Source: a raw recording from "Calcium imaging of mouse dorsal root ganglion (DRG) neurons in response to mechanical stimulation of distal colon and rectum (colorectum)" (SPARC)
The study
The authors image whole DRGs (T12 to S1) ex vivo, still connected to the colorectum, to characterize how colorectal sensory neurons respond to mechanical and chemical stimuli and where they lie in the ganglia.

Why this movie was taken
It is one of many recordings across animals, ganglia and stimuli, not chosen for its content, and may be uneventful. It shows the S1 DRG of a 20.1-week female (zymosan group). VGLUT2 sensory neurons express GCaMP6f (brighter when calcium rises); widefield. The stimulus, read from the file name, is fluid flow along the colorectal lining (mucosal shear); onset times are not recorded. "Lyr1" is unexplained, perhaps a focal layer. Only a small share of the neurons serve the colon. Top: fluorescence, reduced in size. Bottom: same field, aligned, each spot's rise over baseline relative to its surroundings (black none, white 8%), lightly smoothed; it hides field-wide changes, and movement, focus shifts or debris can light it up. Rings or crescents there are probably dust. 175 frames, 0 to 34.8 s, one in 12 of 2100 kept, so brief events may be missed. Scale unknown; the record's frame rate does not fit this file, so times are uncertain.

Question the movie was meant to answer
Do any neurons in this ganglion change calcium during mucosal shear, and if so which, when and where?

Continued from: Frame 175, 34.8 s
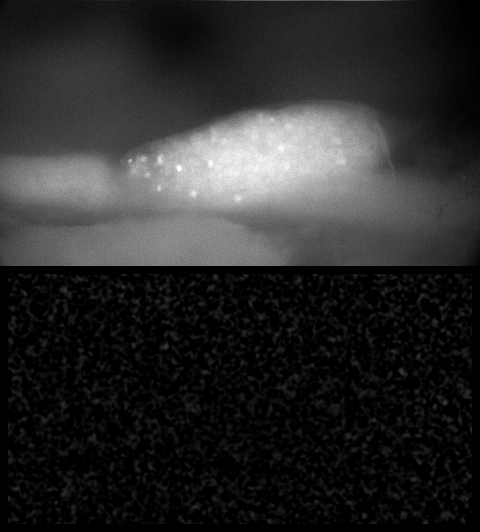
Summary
The S1 ganglion houses VGLUT2 sensory neurons whose endings lie in peripheral tissue, for a few of them in the colorectum. Spikes reaching a soma admit calcium through voltage-gated channels, and GCaMP6f brightens; when spiking stops, calcium is cleared and the signal fades, here with a time constant near one second.

The ganglion and tissue were quiet until 5.8 s, when the whole preparation was abruptly displaced. It then stayed slightly displaced and rocking until 27.6 s and lay still after 28 s, which probably marks the flow. Two lower-margin neurons had loaded calcium by 6.6 s, and an interior neuron was clearly active by 7.2 s. The deeper lower-margin neuron was near baseline by about 10 s. The interior neuron held to about 11 s, was a trace by 13.2 s, and gave small pulses between about 15 and 17 s and between 21 and 25 s. The cell beside a steadily bright soma stayed active to about 17.6 s, fell almost to baseline by 20 s, resumed at 20.4 s and fired unevenly until it began clearing at 27.6 to 27.8 s. All were at baseline from about 30 s to 34.8 s. Sustained signals probably reflect repeated spiking, though spikes were not recorded.

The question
Yes. Three neurons change calcium convincingly: two at the lower margin, both present at 6.6 s, and one in the interior above the first, present with them at 8.8 s. All are absent at 0.0 and 34.8 s. At 22.0 s the persistent lower-margin cell is strongly active again after its pause. A fourth, fainter cell above the deeper lower-margin one flashes for about half a second near 13.0, 15.2, 19.0 and 28.2 s, and an upper-margin site is weakly active between about 22 and 29.6 s; both are probable. The main responses begin within a second of the displacement and the last strong one ends as it is released, so flow is the likely driver, although its switch was not recorded. A second shear recording of this ganglion shows the same kind of movement from about 5 to 28 s and the same three cells plus the flashing one, so chance spontaneous firing is unlikely. Wall stretch or nerve traction accompanying the flow is not excluded. Silent, deep or weakly firing cells could be missed.

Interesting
First, the three neurons stayed active for very different times under what looks like one continuing stimulus. They could be rapidly and slowly adapting afferents, or have endings that experienced different forces. I am confident of the durations, unsure of the cause. Repeated timed flow steps, with single-fibre recording, would test this.

Second, the strongest neuron paused and resumed near 20 s while the tissue kept rocking unchanged. Flow probably did not stop, so intrinsic bursting, adaptation or local gut force is likelier. A similar earlier preparation was bathed in nifedipine (PMC6513768), which should weaken gut contractions; if it was used here, contraction is a weaker explanation. Recording luminal pressure and contraction together would separate these.

Third, a recording of this ganglion with distension shows the persistent and interior cells responding to pressure as well, the persistent one at all four steps. Cells answering both shear and low-pressure distension would be called muscular-mucosal, a class an earlier survey found in L6 but not in S1 (PMC6513768). They may be a rare or zymosan-altered class, or flow may simply stretch the wall. I hold this loosely. Flow at fixed luminal pressure, and matched saline animals, would help. The steadily bright somata responded to none of this visibly, so resting brightness is no guide to which cells serve the colon.

